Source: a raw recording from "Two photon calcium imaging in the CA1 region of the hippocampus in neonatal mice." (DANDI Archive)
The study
The authors image calcium in hippocampal CA1 of awake, head-fixed mouse pups aged 5 to 12 days while recording spontaneous movements. They ask how pyramidal cell and interneuron activity relates to the pup's own movements, and whether this changes with age.

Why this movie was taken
It is one of many recordings across pups, ages and depths, not chosen for what it shows, so it may be uneventful. It shows spontaneous activity in a postnatal day 6 GAD-Cre pup, in the lower part of the CA1 pyramidal layer. The single grey panel is two-photon GCaMP6s fluorescence, virally expressed in both cell types; brightening reports calcium rises. The tdTomato interneuron channel is not shown, so cell types cannot be told apart by label. The clip runs 0 to 59.36 s (168 frames, about 0.36 s apart, each averaging 3 raw frames). Pixels are nominally 1 µm after 2x enlargement. The authors motion-corrected it; edges are trimmed, smoothing is light and contrast is fixed. Movement can still shift the focal plane; orientation may be rotated or mirrored. Recorded events: 19 twitches between 0.4 and 40.2 s (none listed between 33.0 and 40.2 s); complex movements at 40.8-59.4 s.

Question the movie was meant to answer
How does fluorescence in this CA1 field vary over the minute, and does it bear any relation to the recorded movements?

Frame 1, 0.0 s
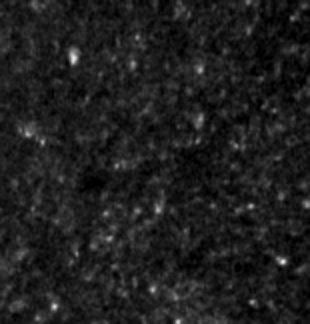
The lower CA1 pyramidal layer is a dense sheet of excitatory pyramidal cell bodies, threaded by dendrites, axons and scattered GABAergic interneurons. When these cells fire, calcium enters through voltage-gated channels and binds GCaMP6s, which brightens within a fraction of a second and fades over a second or more, so each transient is a smeared record of spiking. At postnatal day 6 this circuit is still wiring up. Work in other pups shows that many twitches, brief jerks typical of active sleep, send sensory feedback through the spinal cord and cortex to the hippocampus, where they often precede bursts of synchronous firing. Local inhibition matures over the following days and is thought to weaken that coupling. The recording tests whether this field lights up after the pup's movements.

At the start, just before the first listed twitch at 0.4 s, the network looks mostly quiet: most of the tissue sits at a dim, grainy level, with no population-wide brightening. A few scattered compact spots stand out, probably parts of cell bodies or processes with raised calcium or strong indicator expression; one frame cannot separate these. The dark gaps may be vessels, nuclei or cells expressing little indicator. Without tdTomato, none can be assigned to a cell type.

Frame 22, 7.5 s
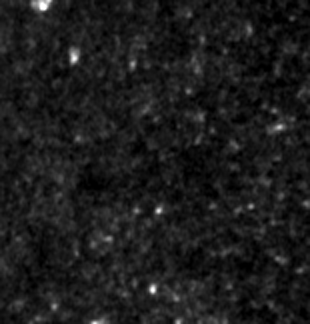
A few cells and processes are firing here and there, each on its own schedule, while most of the layer stays dim. About a second after the 0.4 s twitch there is no field-wide brightening. By 2.5 s a small ring-shaped cell below the upper-left bright spot has lit up; its dark centre fits a nucleus, from which GCaMP6s is largely excluded, and it fades over the next few seconds. Around 3.6 s several separate spots, mostly in the right half, and the cell below centre brighten within about a second of one another. Most then decay, but an elongated structure near the right edge peaks near 5 s and is still fading at 7.5 s, while a cell at the top-left edge becomes very bright and stays so.

The left-hand pair that was bright at the start goes dark, so some early spots were raised calcium, not just strong expression. Opposite changes across the field argue against a simple focus shift. The loose cluster near 3.6 s comes about a second after the 2.5 s twitch, so weak shared input is possible; yet the twitches at 1.3, 4.9 and 6.4 s were followed by no such cluster and total fluorescence barely changed, so coincidence is just as likely.

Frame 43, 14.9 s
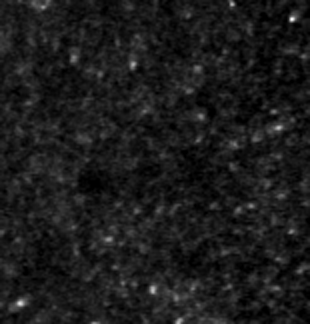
Calcium is falling in several cells that were active earlier, while a few others fire briefly, so activity stays sparse and is passed among individual cells rather than shared by the layer. The top-left edge cell stays at its brightest until about 9 s, then fades to a faint ring by 14.9 s, as expected of a cell body clearing calcium around its nucleus. The upper-left spot stays bright until 10 s and declines over the next five seconds, probably as sustained firing ends. Its neighbour to the right holds steady, which argues against a uniform loss of focus.

A cell or process near the upper-right corner lights up from 9.2 s, dims, and lights up again by 14.2-14.9 s, consistent with two separate bursts. Spots at the top edge and lower-left corner rise with that second burst, at 14.2 s. Three distant spots rising about 0.7 s after the 13.5 s twitch could share an input triggered by it, or coincide by chance; the first upper-right burst began before the 10.4 s twitch, and neither that twitch nor the one at 7.8 s was followed by a field-wide rise. The elongated right-edge structure brightens again by 14.9 s, so its activity has renewed.

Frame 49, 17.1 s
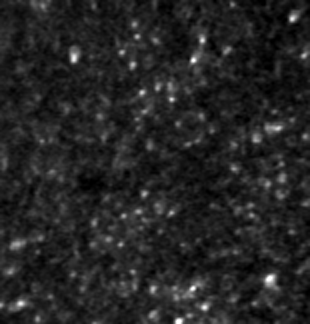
The network now shifts from scattered firing to its first clearly coordinated event. Until about 16.0 s the layer stays mostly dim, with only local changes: a rounded spot beside the elongated right-edge structure brightens by 15.3 s, and a cell at lower right starts to rise around 15.6 s. About 25 sites are up at 16.4 s and about a hundred by 17.1 s, across the top centre, lower left, right side and bottom edge, while the lower-right cell becomes one of the brightest. The upper-left spot recovers, and the upper-right one fades and rises again.

Onsets within about a second suggest shared synaptic input, possibly amplified by local connections, recruiting a subset of neurons. Many of the small spots are probably dendrites, axons or slivers of cytoplasm, so they cannot be counted as cells. A focus shift is unlikely to explain this, since almost nothing dims, the dark gap holds its place and the lower-right cell rises gradually beforehand. A twitch is listed at 16.7 s, within the rise, but the first sites brighten in the frame before it. Feedback from that twitch could therefore strengthen the event, but is unlikely to have started it; one internal or motor signal could have driven both.

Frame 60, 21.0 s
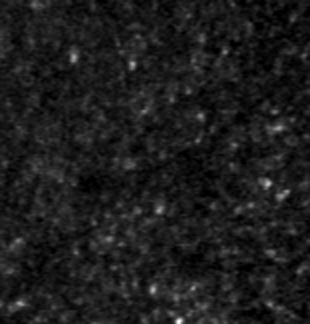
The coordinated event peaks and then winds down, but first it recruits a second set of cells. While the lower-right cell is already starting to fade, by 17.8 s a pair below the elongated right-edge structure brightens, along with a patch near the centre and short segments above and below the lower-right cell. A cell below centre follows, and it and the right-hand pair are strongest around 18.1-18.8 s. Later firing, perhaps relayed through local connections, or longer bursts that keep loading calcium could explain the lag.

Field fluorescence is highest at 17.8 s, is halfway back by about 19.2 s and leaves the layer dim by 21.0 s. Firing has probably stopped or slowed as pumps and exchangers clear calcium and GCaMP6s slowly releases it. The staggered peaks and gradual decay strengthen the case for real activity over a focus shift. The late pair and a bottom-edge spot remain visible, so recovery is uneven. Twitches at 18.4 and 19.7 s fall within this decline without interrupting it, and the late pair was already bright before the first of them, so neither explains the second set.

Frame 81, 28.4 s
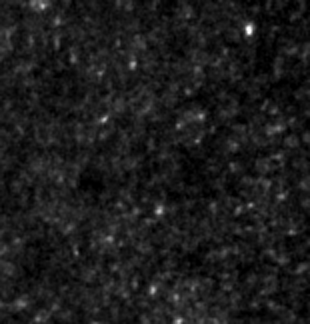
The network has returned to sparse, cell-by-cell firing, with no second coordinated event. The late pair below the elongated right-edge structure dims by about 23.5 s and is faint thereafter, probably as the burst ends and calcium is cleared.

Other cells or processes then brighten in turn: one just above the upper-left spot around 23.1-24.9 s, two on the right half near 24.9 s, and one left of centre that strengthens by 27.0 s. The cell below centre, recruited late in the coordinated event, dims until 24.9 s, peaks again at 26.3-26.7 s and is falling by 28.4 s, so it can join a group event and later fire without one.

A compact top-right spot jumps up at 26.7 s and stays very bright at 28.4 s, suggesting a strong burst or continued firing. The top-left edge also brightens, but near-coincidence of a few sites is weak evidence of shared input. Twitches at 21.1, 22.9 and 27.4 s evoke no field-wide response: total fluorescence barely changes in the second after the later two and keeps falling after the first, while the top-right spot and the cell below centre fire before the 27.4 s twitch.

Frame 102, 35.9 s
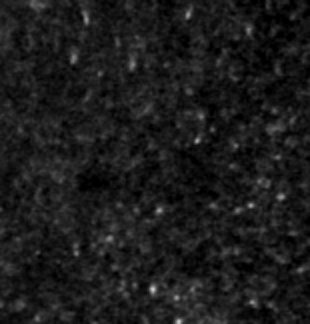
Firing stays sparse, but several cells or processes are active in overlapping, staggered bursts that then subside together. The cell below centre fires again, becoming very bright by 29.5 s and staying so until 32.0 s, while the upper-left spot also recovers by 29.9 s. Two elongated sites at the top edge follow, the left by 30.9 s and the right by 31.3 s; their shape suggests dendrites or other processes. The compact top-right spot dims until 30.6 s and then returns to full brightness by 31.3 s, so it fired at least twice. The first burst of the cell below centre, the upper-left recovery and the right top-edge onset all precede the nearest following twitch, at 30.2 or 31.6 s, and neither twitch brings a field-wide rise.

Between about 32 and 35.9 s these signals fade gradually, as expected when firing slows and calcium is cleared. Much of this falls in the twitch-free period after 33.0 s, so losing movement-related input could contribute, but some sites had already begun to fade before the last twitch and bursts ending by chance would look similar. A right-side spot lights up at 32.7 s, just before that twitch, and then fades too. Smaller bright sites persist, so the network is quieter, not silent.

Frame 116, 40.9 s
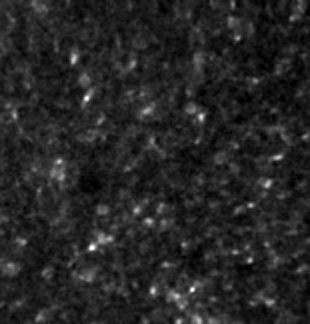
The network passes from isolated firing to a second field-wide brightening, this time beside recorded movement. Between 36.6 and 39.1 s, with no twitches listed, the upper-left spot, an elongated site near the right edge, a top-right spot and a slanted process below the upper-left spot brighten in turn. Such activity therefore needs no twitch.

These sites then dim unevenly, and the layer is still mostly dim at 40.2 s, when a twitch is listed. The rise begins in the next frame, at 40.5 s, with about 25 sites up, and by 40.9 s about a hundred have brightened across the left, centre and bottom, including rounded, probable cell bodies and a branched process near the centre. The first recruits thus follow the twitch and precede the complex movement listed from 40.8 s. Sensory feedback from the twitch fits that delay: in neonatal rats, hippocampal early sharp waves peak about 0.2 s after somatosensory stimulation (PMC10217913). A shared motor or brain-state signal could also precede both movements.

A focus shift may contribute, since new profiles appear as older ones dim, but the dark gap holds its place. A gradual, staggered decay would favour calcium.

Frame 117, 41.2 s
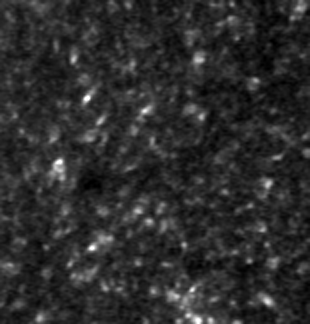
The coordinated event is still building 0.4 s into the complex movement, with cells already active loading more calcium and others joining. Left of the dark gap, a cell that was patchy at 40.9 s is now much brighter, its signal curving round a dimmer centre, as expected of cytoplasm around a nucleus. Neighbouring cells and short processes above the gap strengthen too, as do rounded, probable cell bodies in the upper right half, an elongated site at lower right and a cluster at the bottom edge. A continuing rise fits GCaMP6s still catching up with a burst around the 40.2 s twitch or movement onset, or firing that continues.

Several small spots, including some at lower centre and right, dim within this single 0.36 s frame, faster than GCaMP6s usually decays. A slight focus shift during the movement therefore probably contributes there. Many profiles keep their place while brightening, however, so recruitment remains the likelier main cause.

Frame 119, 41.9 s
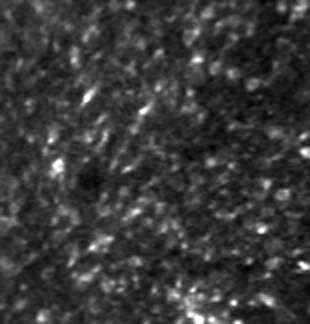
The coordinated event is still growing across the whole field about a second into the complex movement, while individual cells join it at different times. The left and right halves climb in step, so no wave is crossing the layer, but within the right half a cell near the edge first shows as a faint ring at 41.6 s and strengthens by 41.9 s, as expected of cytoplasm filling with calcium around a nucleus. A cell below it, one at the right edge and another farther down that edge brighten over the same two frames, and two rounded, probable cell bodies join in the upper right. The cell left of the dark gap has reached the top of the display range, so any further rise in it is hidden.

The late cells start 0.4-0.8 s or more after movement onset, which leaves more time for sensory feedback than the first recruits had; relay through local connections or a continuing brain-state signal would look similar. Their steady climb favours calcium. However, a pair above centre and a short right-side process dim while slanted, probable dendrites sharpen near the dark gap, so a small focus shift may still contribute.

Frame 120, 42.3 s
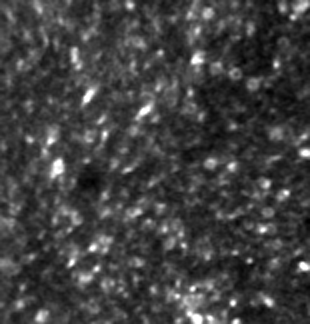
The coordinated event is still climbing about 1.5 s into the complex movement: the field is brighter than in any earlier frame, at about twice its level before the event, and more cell bodies are now recognisable in the right half. Ring-shaped cells stand out in the upper right, lower right and below centre, as expected of cytoplasmic GCaMP6s around nuclei. Two neighbouring cells right of centre also brighten, which probably reflects calcium still accumulating, and the main right-edge and bottom-edge sites stay bright.

Not every new ring need be a new recruit. Many outlines sharpen within one frame, while several slanted streaks near the dark gap and at the top left shrink or vanish, so less movement blur or a small focus change probably reveals some cells that were already active. The streaks I called probable dendrites at 41.9 s may therefore have been partly smear, although two strong slanted profiles in the upper left half persist. The cell left of the gap is still at the top of the display range; its firing may be continuing, or its calcium clearing slowly.

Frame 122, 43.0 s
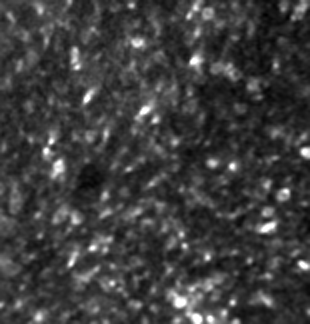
The event is becoming a mixture of late activation and fading, about 2.2 s after the complex movement began. In the lower right, a spot and the faint ring beside it brighten over two successive frames into one elongated, very bright profile. Just above it, a cell that was bright on one side fills out into a complete ring, as expected if calcium rises throughout its cytoplasm. A rounded, probable cell body near the top and a site at the edge of the bottom cluster also climb steadily. These cells are probably still firing or have just been recruited, perhaps by continuing feedback from the movement or by local relay.

Meanwhile the top-right corner, the lower-left edge cell and several small sites dim, so there is no new field-wide rise. Focus still matters: one upper-right ring loses its clean outline and some lower-left profiles turn streaky again, so the elongated lower-right profile could be two neighbouring cells or partly smear.

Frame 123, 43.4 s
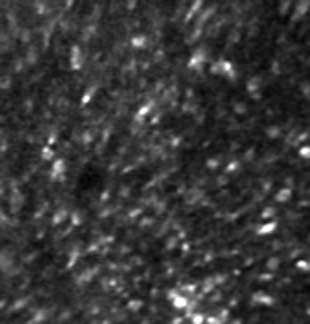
The coordinated event has passed its peak about 2.6 s into the complex movement: fluorescence above the pre-event level was greatest at 42.3-42.7 s and has now fallen by about a quarter in every part of the field. The strongest bottom-edge and right-edge sites stay bright, from continued firing or from calcium that clears slowly. The cell left of the dark gap, the rounded cell near the top and several small lower-right spots dim. The clearest candidate for new activity is in the upper right, where one of two adjoining profiles brightens sharply; a bottom-right site also strengthens.

Much of the remaining local change is probably movement or focus: the small ring at the top edge gives way to parallel slanted streaks, and the right-side ring loses its clear centre within one frame, so these are not reliable signs of falling calcium. The elongated lower-right profile keeps its shape, and its neighbour was a clean ring at 43.0 s, which makes smear a less likely explanation for its length than I suggested; two adjacent cells remain possible.

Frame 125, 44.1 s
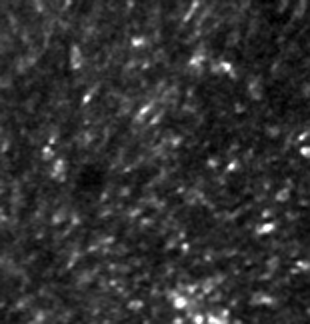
The coordinated event is now in decline, about 3.3 s after complex movements began. Many faint profiles in the lower left and lower right dim over both successive frames, and the ringed cell near the right edge fades while its dimmer centre becomes easier to see. Firing has probably slowed in these cells, leaving pumps and exchangers to clear calcium. The strongest right-edge, bottom-edge and elongated lower-right sites stay bright, so decay is uneven, which supports a real calcium event rather than focus alone.

A spot just above the main right-edge site brightens sharply by 44.1 s, and part of the bottom-edge cluster strengthens, so a few cells or processes may still be firing. The fall comes while complex movements are still listed. If it continues, that would fit a response tied more to movement onset than to ongoing movement, though pauses between movements cannot be excluded. The full ring above the elongated profile shrinks to a compact spot within one frame, which more likely reflects focus than calcium clearance.

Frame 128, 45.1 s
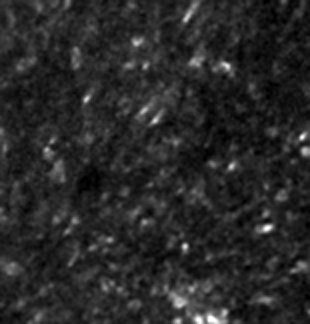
The coordinated event keeps winding down, about 4.3 s after complex movements began, as calcium falls in most of the recruited cells. The rounded cell in the bottom-edge cluster, the main right-edge site, the cell left of the dark gap and many faint lower-right profiles dim step by step while holding their positions. That gradual decay is what pumps, exchangers and slow calcium release from GCaMP6s should produce once firing slows, and it is harder to explain by a focus shift. The elongated lower-right profile fades only slightly, so its cell or cells may have taken up more calcium or may still be firing.

A few sites go the other way. A rounded, probable cell body near the lower-left edge brightens steadily, and one of two slanted profiles above centre strengthens as its neighbour weakens, although residual movement could contribute to that exchange. The network is therefore returning to sparse activity during listed movement, strengthening the link to movement onset without proving it.

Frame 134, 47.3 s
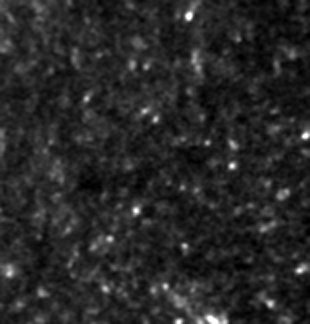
The population event has largely ended about 6.5 s into the listed complex movements, leaving sparse, site-by-site activity. The main right-edge site and the cell left of the dark gap fade over successive frames, consistent with calcium clearance after firing slows. The elongated lower-right profile drops most between 45.1 and 45.5 s, a step that may include a focus change, then keeps falling to about half its 45.1 s brightness by 47 s.

A few sites rise against this decline. A compact one below centre appears around 45.9 s and strengthens by 47.3 s, another, just above the persistent right-side spot, climbs gradually, and the lower-left edge cell also brightens. They are probably individual cells or processes firing anew, without recruiting the field. Continued movement has therefore not sustained the broad response, although actual pauses cannot be excluded.

The slanted pair above centre and the top-edge streak shrink to compact spots. Slanted profiles had lasted for several seconds and their angle differs between parts of the field, which is hard to explain by a jolt; a lasting shift or tilt of the tissue that cut through oblique processes fits better, though some smear remains possible.

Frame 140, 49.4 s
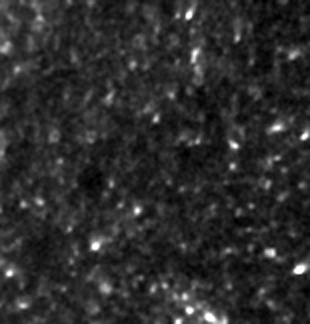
A new wave of activation is building about 8 s into the complex movements, after another second of near-quiet. Until 48.3 s signals mostly hold or fade: the right-side spot and a short paired profile in the lower right dim gradually, as expected when calcium clears. A site low on the right edge then climbs from 48.3 s, a spot in the lower left and an elongated site near the right edge follow from 48.7 s, and small sites in the bottom-edge cluster and left of the dark gap join by 49.1-49.4 s. By then about 80 sites in all parts of the field have brightened, so this is a third broad event, though far weaker than the one that began near 40.5 s.

Rises spread over about a second at separate sites, while some neighbours hold position or fade, favour renewed firing over a focus shift, although the latest sites could partly be focus. A fresh bout of movement may be recruiting them, but an internal network event or local relay would look similar. The period after 47 s is therefore less clearly decoupled from movement than I suggested.

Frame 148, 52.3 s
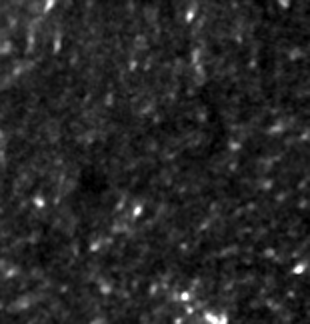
The third broad event peaks around 50.1-50.8 s and subsides. About a hundred sites in all parts of the field are up at its height, a reach close to that of the 17 s event. A probable cell body below and left of the dark gap jumps in brightness by 49.8 s, stays strong to about 52 s and is dimmer by 52.3 s, a fast rise and slower fall that fit a burst followed by calcium clearance. A rounded lower-left cell rises more modestly to about 50.8 s, while the elongated site near the right edge stays bright until then; both decline afterward. One bottom-edge site brightens by 49.8 s and remains bright, so the decay is uneven. The wave could reflect an internal network event or movement-related drive; it rises and falls within movement listed as continuous, and no movement strength is available.

A top-left edge site grows from 51.2 s, probably a newly active cell or process. At 52.3 s, however, several upper-left profiles abruptly become streaks while lower-left sites dim together, so movement or focus probably exaggerates this final change.

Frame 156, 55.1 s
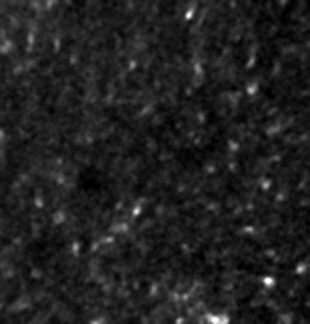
The layer is back to single cells taking turns, and one lower-right cell gives the clearest individual transient of this stretch. It is not distinguishable at 52.6 s, appears as a faint ring at 53.3 s, as expected of cytoplasm around a nucleus, and by 54.0-54.7 s is among the brightest in the field. A climb over about a second suggests a burst of spikes loading calcium faster than it is cleared. The loss of its dark centre could reflect a small focus change or light from bright cytoplasm above and below the nucleus.

An upper-right spot follows by 54.7 s, and smaller sites at lower left and right of centre strengthen by 55.1 s. Meanwhile the cell left of the dark gap, the bright spot above the bottom edge and the right-edge site fade gradually, consistent with calcium clearance. All this occurs within listed complex movements, which do not recruit the field during these three seconds.

The upper-left streaks persist for over two seconds, so they were not just a momentary jolt at 52.3 s; they may be real processes or a lasting focus offset.

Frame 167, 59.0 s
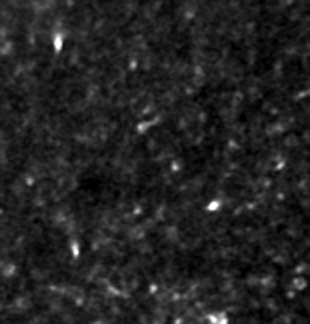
As the recording ends, the layer is still firing cell by cell, with a few sites sustaining long bursts while the rest stays dim. A compact site right of centre is absent at 55.1 s, very bright by 55.8 s and still so at 59.0 s. The site just above the upper-left spot, last prominent as a streak near 53 s, fires again from 55.8 s and stays bright, while the upper-left spot itself is silent. Such plateaus suggest continued or repeated firing, although both sites reach the top of the display range, which would hide a partial decay. A lower-left spot joins at 55.8-56.5 s with a faint extension, perhaps a dendrite, running toward a ring-shaped cell that lights briefly and fades by 58.3 s. A knobbed, tapered profile above centre emerges from about 56.2 s and peaks near 58 s, probably a process or part of a cell body with its dendrite. The lower-right cell fades over about three seconds, consistent with calcium clearance after its burst.

Complex movements continue without another field-wide response. Of the minute's three broad events, the one near 41 s began after a twitch and before the complex movement, the one at 17 s began just before its nearest twitch, and the one near 50 s arose within continuous listed movement, so a link to movement is plausible but unproven.

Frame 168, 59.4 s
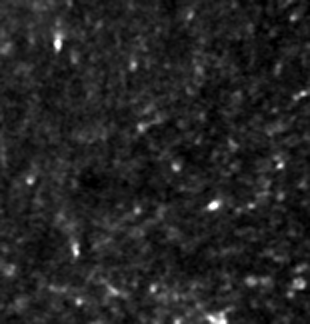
The layer ends the minute as it spent most of it, with single cells and processes changing independently and no field-wide rise in the last frame of the listed complex movements. In the lower right, a rounded, probable cell body that was a faint disc at 59.0 s becomes clearly bright, while its immediate neighbour dims slightly. That local contrast suggests a fresh burst loading calcium into one cell, though a single 0.36 s step cannot exclude a small focus change. The nearby ring-shaped cell also becomes brighter and less cleanly hollow, and a spot near the top-right corner appears; both are equally provisional.

The knobbed profile above centre keeps fading, as expected if calcium is being cleared after its peak near 58 s. The compact site right of centre stays at the top of the display range, so its firing may have continued or repeated, or a large calcium load may be clearing unseen. The recording stops here, so it cannot show whether activity changes once movement ends.

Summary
In the CA1 pyramidal layer, spikes let calcium into cells, where GCaMP6s reports it with a slow decay; immature circuits can be recruited together by sensory or internally generated input. For most of this minute only scattered cells and processes fired, each on its own schedule (0.0 and 28.4 s). Three broad events interrupted this. In the first, about 25 sites were up by 16.4 s and a hundred by 17.1 s; it peaked at 17.8 s, a second set of cells at 18.1-18.8 s, and most had faded by 21.0 s. Activity then stayed sparse, including bursts in the twitch-free interval after 33.0 s. The second and by far the largest began at 40.5 s, after the 40.2 s twitch and before the complex movement listed from 40.8 s. It raised about nine-tenths of the field, both halves in step, peaked at 42.3-42.7 s, was halfway down by about 44 s and largely over by 47.3 s. A third, close in reach to the first, built from 48.7 s, peaked at 50.1-50.8 s and ended by about 52 s; single-site firing continued to 59.4 s. Gradual, uneven decays support real calcium changes, although the field kept a changed appearance after 41 s, so focus or tilt altered some profiles.

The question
The movie answers partly. Fluorescence varied through sparse, asynchronous transients plus three broad events. Most twitches did nothing visible: averaged over the 17 between 1.3 and 33.0 s, field fluorescence did not rise in the following second. Only two of the 19 twitches lie beside a broad event. The one at 16.7 s came just after the first sites had brightened, so it is unlikely to have started that event. The one at 40.2 s preceded the large event by one frame, a delay compatible with sensory feedback; in neonatal rats, hippocampal early sharp waves peak about 0.2 s after somatosensory stimulation, but also arise without movement (PMC10217913). That event had faded by 47.3 s although complex movements were still listed, and the third arose within them, so listed movement did not set the level of activity; pauses, movement strength and brain state are unknown. Activity at 36.6-39.1 s shows that sparse firing needs no listed twitch. One event following a twitch cannot establish a cause, and focus changes altered part of it.

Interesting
1. Some sites stayed bright for seconds. The top-right one (26.7 to about 32 s) dipped at 30.6 s and recovered, so it fired at least twice; the one right of centre (55.8-59.4 s) sat at the top of the display range, which hides its time course. Repeated bursts, an interneuron's sustained firing or poor calcium clearance could explain this. Adding tdTomato and targeted electrical recording would test it.

2. Recruitment was staggered: some cells lit one to two seconds after the first in the 17 s event, and near 41 s single cells joined up to a second or more late, although the left and right halves rose together. This could reflect local relay, separate inputs or longer bursts. I am moderately sure of the first delay, less of the second because of blur. Faster imaging with spike inference over many events would show whether the order repeats; blocking local synapses could test relay.

3. The cell below centre was active from 3.6 s, joined the first event, then peaked without one at 26.3-26.7 s and again around 29.5-32.0 s. It may be unusually excitable or receive several inputs. I am fairly sure of the peaks, not of cell type. Tracking it across sessions could show whether it is persistently active.

